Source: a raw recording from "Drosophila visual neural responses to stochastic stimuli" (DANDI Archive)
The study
The authors alter ion channel expression in single cell types of the motion-detection circuit of living Drosophila and ask how the timing of excitatory and inhibitory inputs affects the speed tuning of the direction-selective cells T4 (light edges) and T5 (dark edges). T4 receives excitation from Mi1 and Tm3 and inhibition from Mi4 and CT1.

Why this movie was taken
It is one of many recordings of T4/T5 activity in manipulated and control flies. This female overexpresses the potassium channel slowpoke in Mi1; T4 and T5 carry GCaMP6f (brighter when calcium rises). Two-photon imaging of the optic lobe, 930 nm excitation. Left: fluorescence, fixed contrast. Right: dF/F against each pixel's 25th percentile in the clip (black -47.6%, white +498.4%). The clip covers raw frames 1-780 of 12762, 0 to 59.69 s, 195 frames, four raw frames averaged in each (about 0.31 s, assuming 13 Hz; the header's 3 Hz is taken as an error). Smoothed by 1 px; scale and orientation unknown. The session included isolated bars, but the stimulus during this clip is not stored. Stored frames appear already motion-corrected; 16 raw frames were moved back, so black margins, jumps and edge artefacts are possible. Stripes or uniform flicker are probably stray stimulus light. The clip was not chosen for its content.

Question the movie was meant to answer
When and where does calcium fluorescence in T4/T5 cells change during the visual session, if at all, in a fly with altered Mi1?

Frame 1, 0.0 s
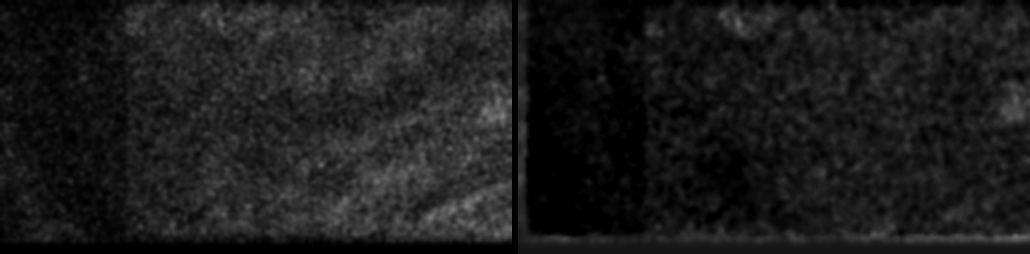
T4 and T5 cells compute the direction of moving light and dark edges. In other work, T4 dendrites collect input in the proximal medulla and T5 dendrites in the lobula, and both send axons to four lobula plate layers, one per preferred direction (PMC6361130). T4 responds when excitation from Mi1 and Tm3 and inhibition from Mi4 and CT1 arrive with the right relative timing. Here Mi1 carries extra slowpoke, a calcium-activated potassium channel, which probably cuts Mi1's depolarization short. Mi1 also synapses onto T4's other input cells, including CT1 (PMC5435463), so both excitation and inhibition could shift. T5 lacks direct Mi1 input, but its signal cannot be separated from T4's where their terminals intermingle.

At the start, most of the labelled neuropil is near its resting calcium level: GCaMP6f is dim, and dF/F is low and grainy across most of the tissue, including the close-up. Oblique bands of fluorescence separated by darker gaps could be lobula plate layers, though the orientation is unknown. Two small patches, one beside these bands and one at the far margin of the tissue, stand above baseline, but with the brain still shifting they are weak evidence for active processes. The straight-edged darker strip is blank fill from realigned raw frames, not a tissue border, silenced cells or a change in the stimulus.

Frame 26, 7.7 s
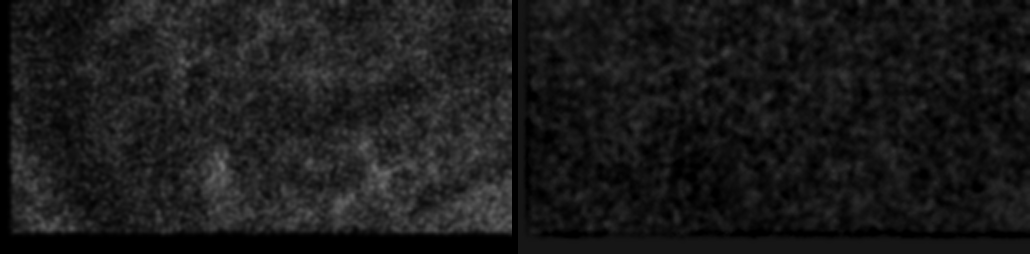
T4 and T5 show no sustained calcium response here, and most of the labelled neuropil returns to, or stays at, resting GCaMP6f level. The two patches raised at the start are gone by 0.3 s, faster than GCaMP6f would normally clear a strong rise, so they were probably noise or brain movement.

The layered bands at the tissue corner are bright by 0.6 to 0.9 s and fade over the next few seconds. Since the image border shifts over the same time and dF/F is highest along it, this is probably mostly movement. An elongated patch of neuropil becomes distinct by 2.5 s and remains to 7.7 s with almost no dF/F, so it is probably well-labelled terminals or dendrites entering the focal plane, not cells newly driven. It and a second patch rise faintly at 3.7 s and have fallen back by 5.2 s, the best candidate for a weak, local calcium transient.

Most of the tissue is equally quiet over these seconds in another slowpoke fly, so the simplest reading is that no effective moving pattern was on the screen. Altered Mi1 is not needed to explain the quiet.

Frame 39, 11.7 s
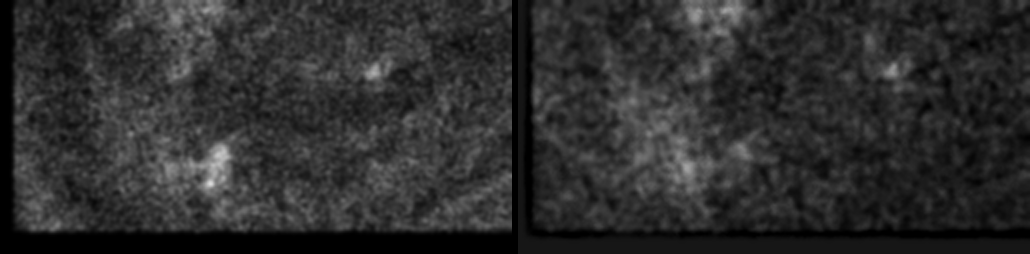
T4 and T5 processes now show their first clear calcium rises, in two episodes. From 9.2 to 10.2 s dF/F rises along the edge of the layered bands and, from 9.5 s, in a second site between them and the elongated patch; both are fading by 10.5 s. The image border hardly shifts, so movement is an unlikely cause. The whole field also brightens from 8.9 s by about the same amount in dim and bright tissue, as added light would, so this diffuse part is probably stray stimulus light from a brightening screen, not calcium.

The second episode begins at 11.1 s, when a small spot rises near the far margin, on the patch's side away from the bands. By 11.4 s it has become a narrow line of active processes, and by 11.7 s the line has dimmed while a broad area nearer the patch has risen, along with separate spots. Activity is therefore advancing toward the patch, which itself brightens and gains a side branch.

T4 and T5 are retinotopic, so a moving edge would drive such a sequence. Four other flies, including a Mi1-driver control, become active at the same times in their sessions, so a shared visual stimulus explains this better than spontaneous activity. It also means that the advance does not depend on Mi1 slowpoke.

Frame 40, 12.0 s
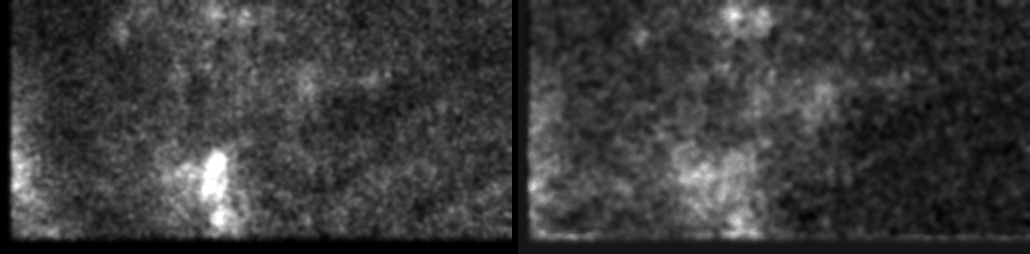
The calcium wave reaches the elongated patch: T4 and T5 processes in and around it rise strongly within about 0.3 s, and the patch becomes the brightest structure in the neuropil. A second spot appears just beyond its end, and dF/F spreads across the patch and the tissue beside it. The patch's dF/F only matches that of its dimmer surroundings because its resting fluorescence is already high. Synaptic depolarization opening calcium channels in neighbouring terminals or dendrites could produce such a cluster.

The line of processes active at 11.4 s, farther out, has largely dimmed, as expected if input has moved on and calcium is being cleared behind it. The layered bands ahead of the wave remain near baseline. The isolated spot seen at 11.7 s dims, and the far tissue margin starts to brighten.

The image border shifts between these two moments, so movement in depth may add to the size of this step. It is unlikely to be the main cause, because other flies, including a control without the Mi1 manipulation, show a rise at the same time in their sessions.

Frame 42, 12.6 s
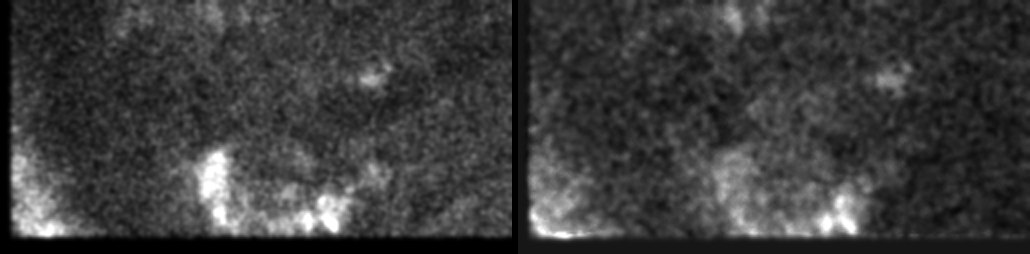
The calcium wave passes the elongated patch and continues through the T4/T5 neuropil on the other side. At 12.0 s it is strongest in the patch and the tissue on its near side. By 12.3 s small spots have risen on the patch's opposite side, and by 12.6 s a brighter cluster has appeared farther along, while dF/F on the near side has fallen. The isolated spot seen at 11.7 s rises again at the same place by 12.6 s.

The patch holds its position while its neighbours rise and fall, so sideways drift cannot explain the sequence. The tissue corner jumps at 12.3 s with no shift of the image border and then begins to fall, so it too is probably mostly a calcium response, in tissue outside the line of the wave.

Neighbouring columns are probably depolarized one after another, with calcium cleared behind them, as a moving edge or bar crossing the retinotopic map would do. Sequences with the same timing occur in other flies, including a control, so the wave is probably visual and not a product of altered Mi1. The field is still brightening uniformly, probably from stray stimulus light. That suggests a light edge and so T4, but T5 cannot be excluded.

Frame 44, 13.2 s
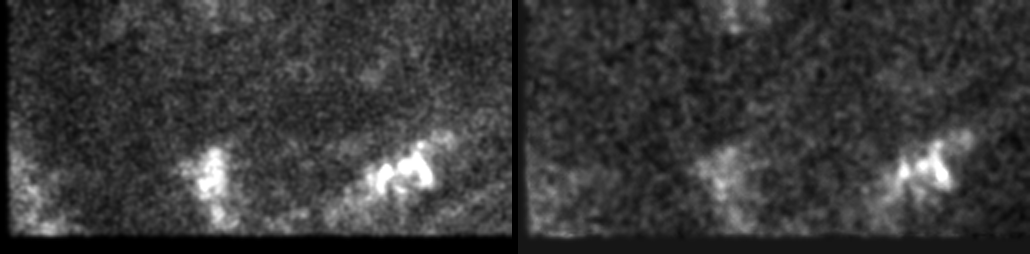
The calcium rise keeps advancing through neighbouring T4/T5 processes. The cluster active at 12.6 s has largely fallen by 12.9 s, when a row of small, elongated spots rises beyond it. By 13.2 s the strongest dF/F has moved farther the same way, leaving a faint trail, while the elongated patch stays in place. Movement in depth would hardly produce such ordered, local steps.

The spots are probably terminals or dendritic segments of neighbouring columns, each depolarized briefly before calcium is cleared and GCaMP6f releases it. The active strip runs roughly parallel to the faint bands beside it, which show little dF/F. If these are lobula plate layers, one layer, and so one preferred direction, is responding. An edge or bar crossing the retinotopic map would fit. The same advance occurs at this time in a control fly, so it needs no effect of Mi1 slowpoke.

The isolated distant spot fades without joining the advance.

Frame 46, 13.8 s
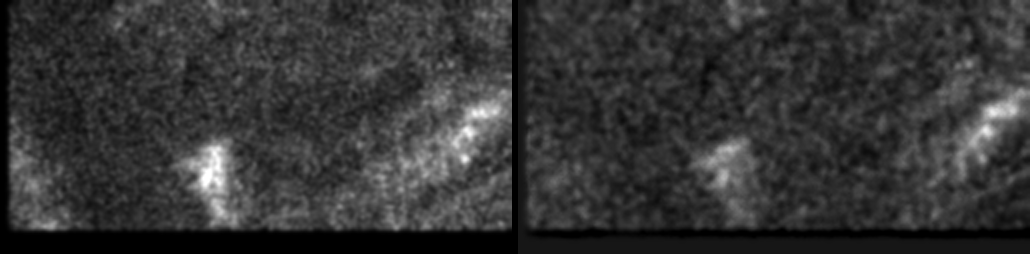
The calcium rise moves on through the T4/T5 strip and weakens as it reaches the imaged edge. The processes brightest at 13.2 s are still active but dimmer at 13.5 s, while spots farther along rise. By 13.8 s the first group is near baseline and dF/F is concentrated in the last stretch, so the rise may continue out of view. Each site therefore falls within about 0.6 s, compatible with brief depolarization followed by calcium clearance and GCaMP6f's own decay. Successive sites overlap, probably because neighbouring columns are driven in quick succession and the indicator outlasts their input. From the first line of active processes to this edge, the crossing has taken about 2.4 s.

The strip stays narrow and the bands beside it remain quiet, which still fits one responding lobula plate layer, though a row of dendrites is possible. The elongated patch behaves differently: it has lost only about a third of its peak dF/F since 12.0 s, so prolonged input, slow clearance or a persistent focus change could contribute there.

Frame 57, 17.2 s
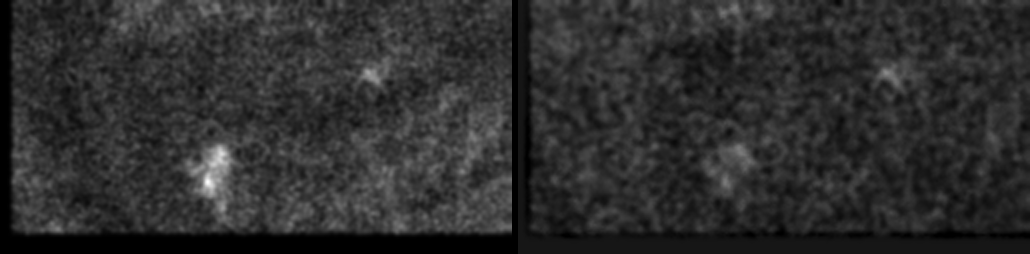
The calcium wave is over: the last active stretch of the T4/T5 strip, still bright at 13.8 s, is near baseline by 14.5 s and stays there to 17.2 s. The faint bands beside it remain visible at 15.1 and 15.4 s, so the tissue had not simply left focus. More likely, excitation ended, pumps and buffers removed calcium, and GCaMP6f released what it had bound. No second wave follows, which fits a single passing edge. The field-wide brightening stays on after the wave, as if the screen had been left light behind a bright edge; it lifts dF/F slightly everywhere and is not activity.

The elongated patch behaves differently. Its dF/F declines slowly over several seconds, while its lower extension shortens and its outline becomes rounder, so slow clearance or sustained input and slow focus drift probably both contribute. A small isolated spot, at the site that had flashed at 11.7 and 12.6 s, is distinct by 15.1 s and persists to 17.2 s with weak dF/F. It is probably a locally active terminal or dendrite. Neither site shows what Mi1 slowpoke does.

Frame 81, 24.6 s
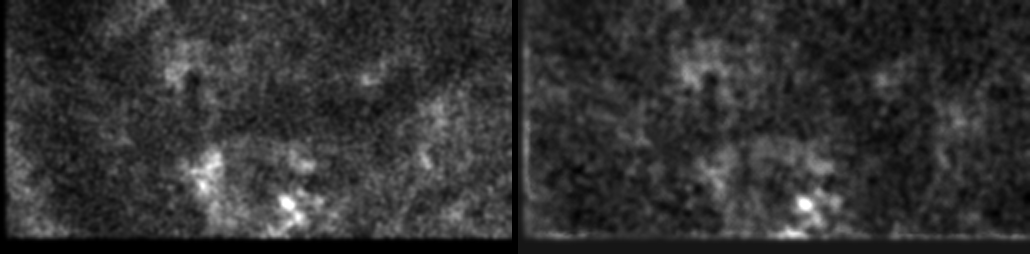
One small T4/T5 process first has a strong, isolated calcium rise. The spot that was faint at 17.2 s is a bright hooked process by 18.5 s, has lost about half its peak by 20.3 s, rises a little again near 21 s, and is low but not at rest by 23.4 s. It holds its place while neighbouring tissue stays quiet, so local activity is more likely than drift into focus. Prolonged or repeated depolarization of one terminal or dendrite probably outlasts the brief rises in the earlier strip.

From about 21.5 s branched processes among the bands rise and stay raised for some 3 s. The field-wide glow starts to fall at about the same time, probably because the screen is darkening. A second wave then begins: a site near the far margin rises at 23.4 to 23.7 s, the patch and the tissue beside it at 24.0 s, and a cluster just beyond the patch at 24.6 s, the same direction as the first wave. Other flies, including a control, respond at this time, so the drive is probably visual. If a dark edge is crossing the screen, T5 would be the likelier responder.

Straight-edged dark strips at 22.2, 23.4 and 23.7 s are blank fill from realigned raw frames. They say nothing about the stimulus.

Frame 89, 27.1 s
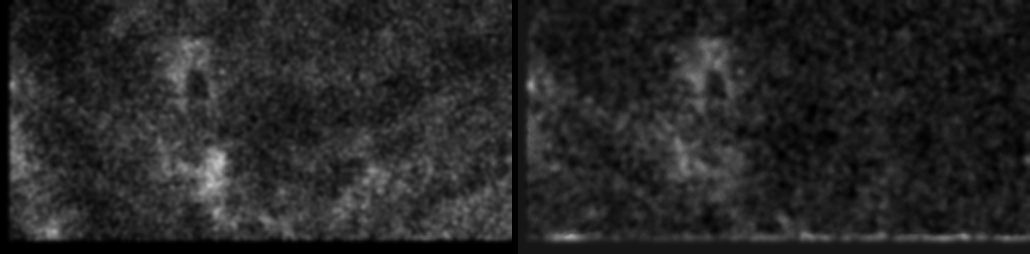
The second calcium wave crosses the T4/T5 neuropil beyond the elongated patch. Within about 0.3 s the cluster active at 24.6 s falls while branching processes just beyond it rise. By 25.5 s the highest dF/F within the tissue has moved on, away from the patch, to a group of thin processes among the oblique bands. By 25.8 s these are near baseline, and this side stays quiet to 27.1 s. The bands remain visible afterwards, so loss of focus hardly explains the fall. Neighbouring columns were probably depolarized in turn, then cleared their calcium.

The wave follows the same strip, in the same direction and at a similar pace, as the first, so the same preferred direction is probably being driven again. It also occurs at the same time in a control fly. The field-wide glow rose during the first wave but falls during this one, so a light edge and then a dark edge moving the same way are plausible, with T4 answering first and T5 second; the stimulus itself is not recorded.

The neuropil around a dark, unlabelled gap, perhaps a trachea or unlabelled cell, rose at 24.0 s with this wave and keeps its raised dF/F to 27.1 s. Such persistence suggests sustained activity or slow clearance, with a possible focus change. Neither reveals an effect of Mi1 slowpoke.

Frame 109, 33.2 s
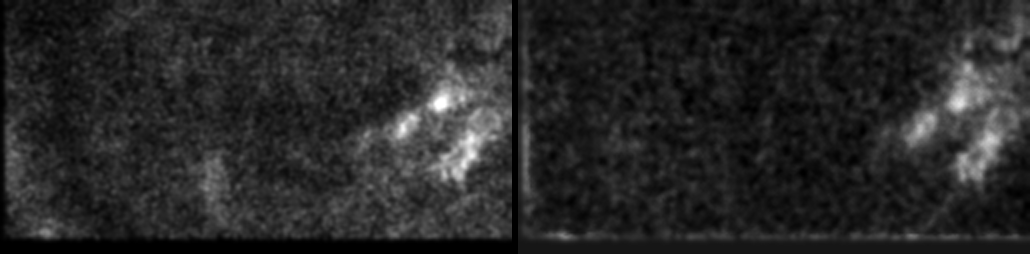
A new, strong calcium wave enters the T4/T5 neuropil from the far end of the oblique bands, after several seconds near rest. The neuropil around the dark gap loses its raised dF/F between 27.1 and 29.2 s while the elongated patch and bands remain visible, so its activity probably ended with slow calcium clearance. From 29.2 to 32.6 s no site clearly responds.

At 32.9 s processes light up only at the tissue margin. By 33.2 s these are dimming, and two roughly parallel rows of processes farther in are bright, separated by a quieter gap. Activity is therefore spreading inward, toward the elongated patch, opposite to the two earlier waves. The patch holds its place and stays near baseline, so movement hardly explains such a local jump. The whole field begins to brighten at the same moment, probably stray light from a brightening screen, and other flies, including a control, respond within about half a second of this time. An edge moving the opposite way is the likely drive.

One of the two rows lies along the strip that carried the earlier waves; the other is new. If they are two lobula plate layers, cells with different preferred directions are briefly co-active; two dendritic rows are also possible.

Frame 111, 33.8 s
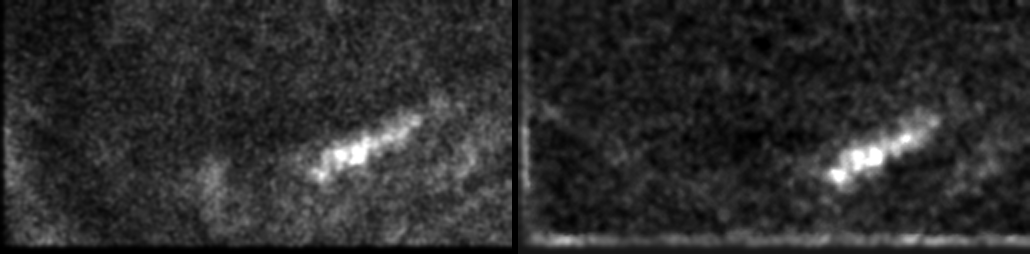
The new calcium rise becomes a wave that travels toward the elongated patch, opposite to the two earlier waves. In one T4/T5 row, the middle peaks at 33.5 s as the far processes begin to dim and the near end lights up; by 33.8 s the far processes have dropped and the strongest dF/F is at the near end, with a fading trail behind. Neighbouring columns are probably depolarized in turn, while calcium clearance and GCaMP6f decay lag behind. The image border shifts, but the patch barely moves, so drift does not explain this order.

The parallel row behaves differently: it falls by more than half without advancing. Sustained co-activity of two lobula plate layers therefore looks less likely; the second row may have responded only briefly, perhaps to an onset or to motion in its non-preferred direction. The row now carrying the wave lies beside the strip that carried the two earlier waves, and the fading row lies on that strip. Opposite directions therefore use neighbouring rows, as expected if T4/T5 subtypes with opposite preferred directions end in separate lobula plate layers (PMC6361130). A control fly shows activity moving this way at nearly the same time, so the wave does not depend on Mi1 slowpoke.

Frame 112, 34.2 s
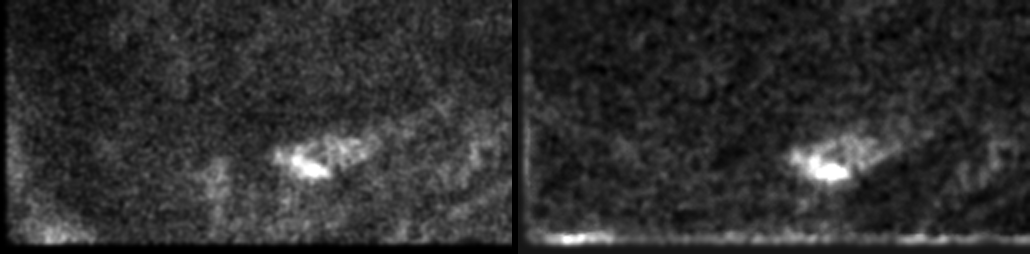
The calcium wave keeps moving toward the elongated patch and becomes more compact, with most of the T4/T5 response now in one cluster at the row's near end. The near processes already bright at 33.8 s merge into this larger cluster, and smaller ones just ahead of it light up. The middle of the row, near its peak 0.3 s earlier, drops to a weak trail. Input has probably moved on to the next columns, while pumps and buffers remove calcium behind it and GCaMP6f releases what it had bound.

The trail breaks up into thin strands around dim gaps, probably fine terminal or dendritic branches no longer masked by the brighter signal. So steep a fall could include some shift in depth, but the elongated patch stays visible in place with little dF/F.

The parallel row stays only faintly raised, supporting a response dominated by one row. A passing edge or bar still fits, but neither the stimulus nor Mi1's contribution can be identified.

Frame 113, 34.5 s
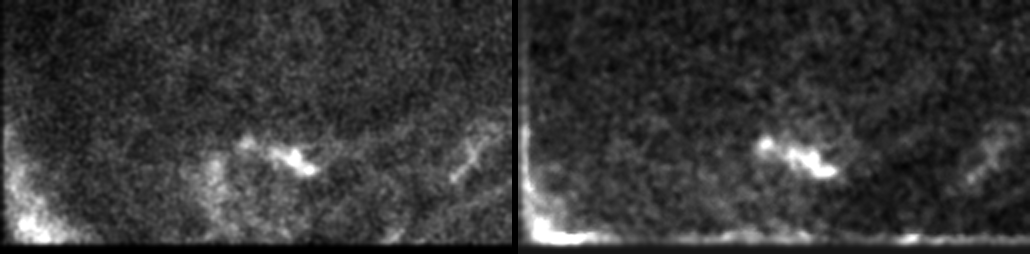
The calcium wave takes another step toward the elongated patch. The compact T4/T5 cluster of 34.2 s narrows to a thin oblique process, and a new spot beyond its leading end now nearly reaches the patch. The trail behind is almost gone. Input has probably passed to the next columns while calcium clears behind it. The patch itself has begun to rise, though it is still much weaker than the process beside it.

The far tissue corner brightens abruptly, from near baseline to about 200% dF/F in 0.3 s. The image border stays where it was at 34.2 s, and the same corner jumped during the first wave, so this is probably a calcium response, in tissue whose retinotopic position is reached at this moment; only the extra-bright rim along the border is an edge artefact.

In the parallel row, a forked process sharpens and its dF/F turns upward again, and faint neuropil reappears around the dark gap. A local calcium rise in the fork is plausible. A small change in depth could add to its sharpness and hasten the trail's loss.

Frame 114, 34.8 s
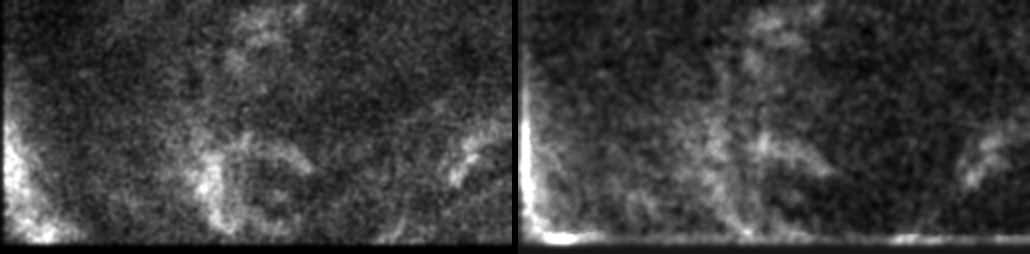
The calcium wave reaches the elongated patch and spreads into a wider front. The T4/T5 process that dominated at 34.5 s drops to a weak arc within about 0.3 s, while the patch peaks at about 160% dF/F, from near baseline 0.6 s earlier. A separate patch across the neuropil and the diffuse neuropil between them rise together with it, and these sites lie roughly along one line across the tissue, at right angles to the wave's advance. One moving edge reaching a row of columns together would recruit them in this way. The spot at the wave's former leading end is still the strongest site along the arc, though much dimmer than before.

The tissue corner stays high and the forked process keeps rising, while the image border holds still. Movement in depth could contribute, since well-labelled neuropil also outlines the dark gap, but the patch also rose when the two earlier waves passed it, so its recruitment now is probably real.

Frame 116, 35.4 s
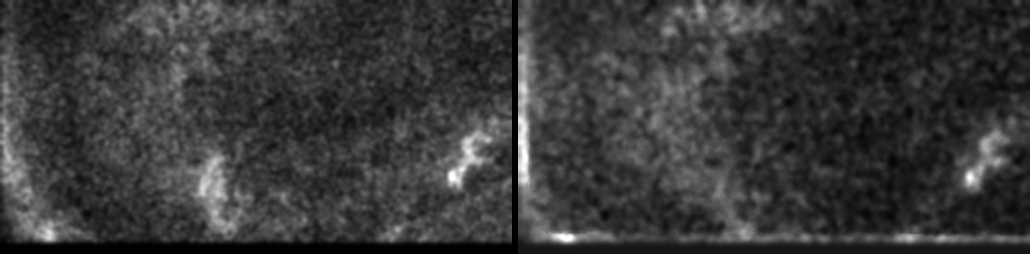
The calcium wave passes the elongated patch and moves on as a broad, diffuse front. The T4/T5 arc is gone by 35.1 s, when dF/F peaks in fine-grained neuropil on the patch's far side; by 35.4 s this is fading. Input has probably passed on to columns whose thin or out-of-focus processes give only a blurred signal. The front has now crossed the tissue in about 2.2 s, a pace similar to the first wave's. The patch falls more slowly than its neighbours, still at about 100% dF/F at 35.4 s, as it did after the earlier waves. The tissue corner and the rim of the dark gap fade together with the front.

The forked process in the parallel row does the opposite: it stays in place and brightens into a beaded strand with strong dF/F by 35.4 s. A local calcium rise there is the likeliest explanation, perhaps in a few terminals or dendritic segments receiving sustained or renewed input, although sharper focus could add to it.

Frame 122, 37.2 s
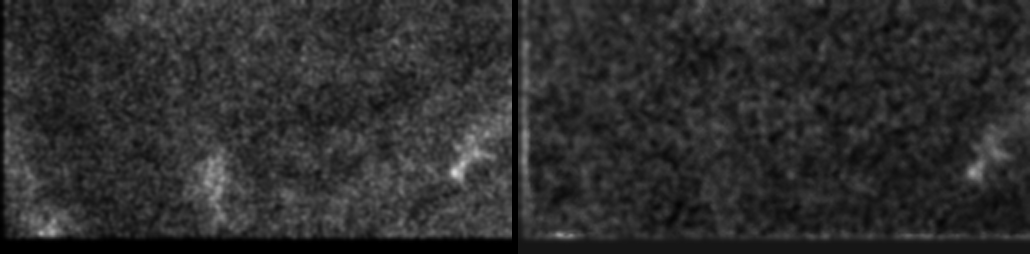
The T4/T5 neuropil returns to rest except for one persistent process. The diffuse rise beyond the elongated patch narrows to a faint strand by 35.7 s and is nearly gone by 36.3 s, so the columns reached last by the wave have probably lost their input and cleared their calcium. The patch keeps declining slowly and is only slightly above its surroundings by 37.2 s, so its brightness combines dense labelling with a slowly fading response. The uniform glow that came on with the wave remains, so the screen is probably still light.

The forked process in the parallel row stays raised throughout, but unevenly: it dims and blurs at 36.3 s, is bright again at 36.6 and 36.9 s, then weakens by 37.2 s. Its terminals or dendritic segments could be receiving repeated bursts of input, since GCaMP6f can fall and rise on this timescale. However, its outline changes from forked to straighter and back, so small depth shifts probably shape these swings. Its raised signal outlasts the wave by nearly 2 s, which suggests a separate, sustained drive, as with the hooked process near 18.5 s. Whether altered Mi1 contributes cannot be told.

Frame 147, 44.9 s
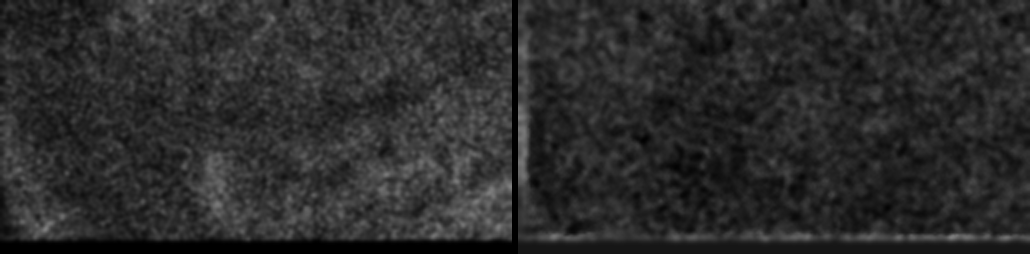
The T4/T5 neuropil rests for several seconds, then shows one brief, local calcium rise. The forked process, still bright at 37.2 s, is lost in its surroundings by 38.5 s. The oblique bands beside it stay visible, so its sustained drive probably ended and calcium was cleared, although a depth shift could have hastened the loss.

No site clearly responds from 38.5 to 41.2 s. At 42.5 s a small curved process appears near the tissue margin, with little dF/F. By 43.7 s it is brighter, and thin curved strands carry moderate dF/F along the edge of the neighbouring band; by 44.9 s they are near baseline. A few terminals or dendrites were probably depolarized briefly. No wave follows within view, so a stimulus crossing the retinotopic map is not evident here.

Movement remains an alternative: the elongated patch dims gradually and the far tissue corner loses its bright core by 44.9 s, both suggesting focus drift. The quiet cannot be attributed to Mi1 slowpoke.

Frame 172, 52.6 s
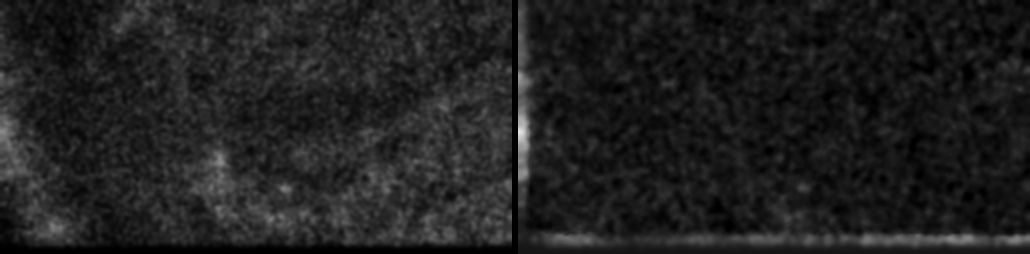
A fourth calcium wave crosses the T4/T5 neuropil toward the elongated patch, as the third did. It starts as a small site at the tissue margin at 45.2 s, becomes an arc among the far bands at 45.5 s, spreads over a broader cluster at 45.8 to 46.2 s, and is a compact cluster in the row's middle and near part at 46.5 s. At 46.8 s it nears the patch. By 47.1 s the patch and a site across the neuropil have risen together, and by 47.4 to 47.7 s the tissue beyond them is active while the bands are near baseline. Each step follows within about 0.3 s, so this is a continuous wave.

It uses the same row as the third wave, and the neighbouring row again rises only briefly, at 45.8 s. The field-wide glow falls over these seconds, whereas it rose with the third wave, so a dark edge moving the same way is plausible. A control fly shows the same wave at this time. The straight-edged dark strip at 45.8 to 46.2 s is blank fill from realigned raw frames.

The patch and the neuropil rimming the dark gap stay raised to about 49 to 50 s, again a slow fall that suggests sustained input or slow clearance. Thin processes among the bands show weaker rises from 47.7 s, clearest between 49 and 51 s; then most tissue is at rest by 52.6 s. Edge dF/F is probably movement, and Mi1 slowpoke's effect remains untested.

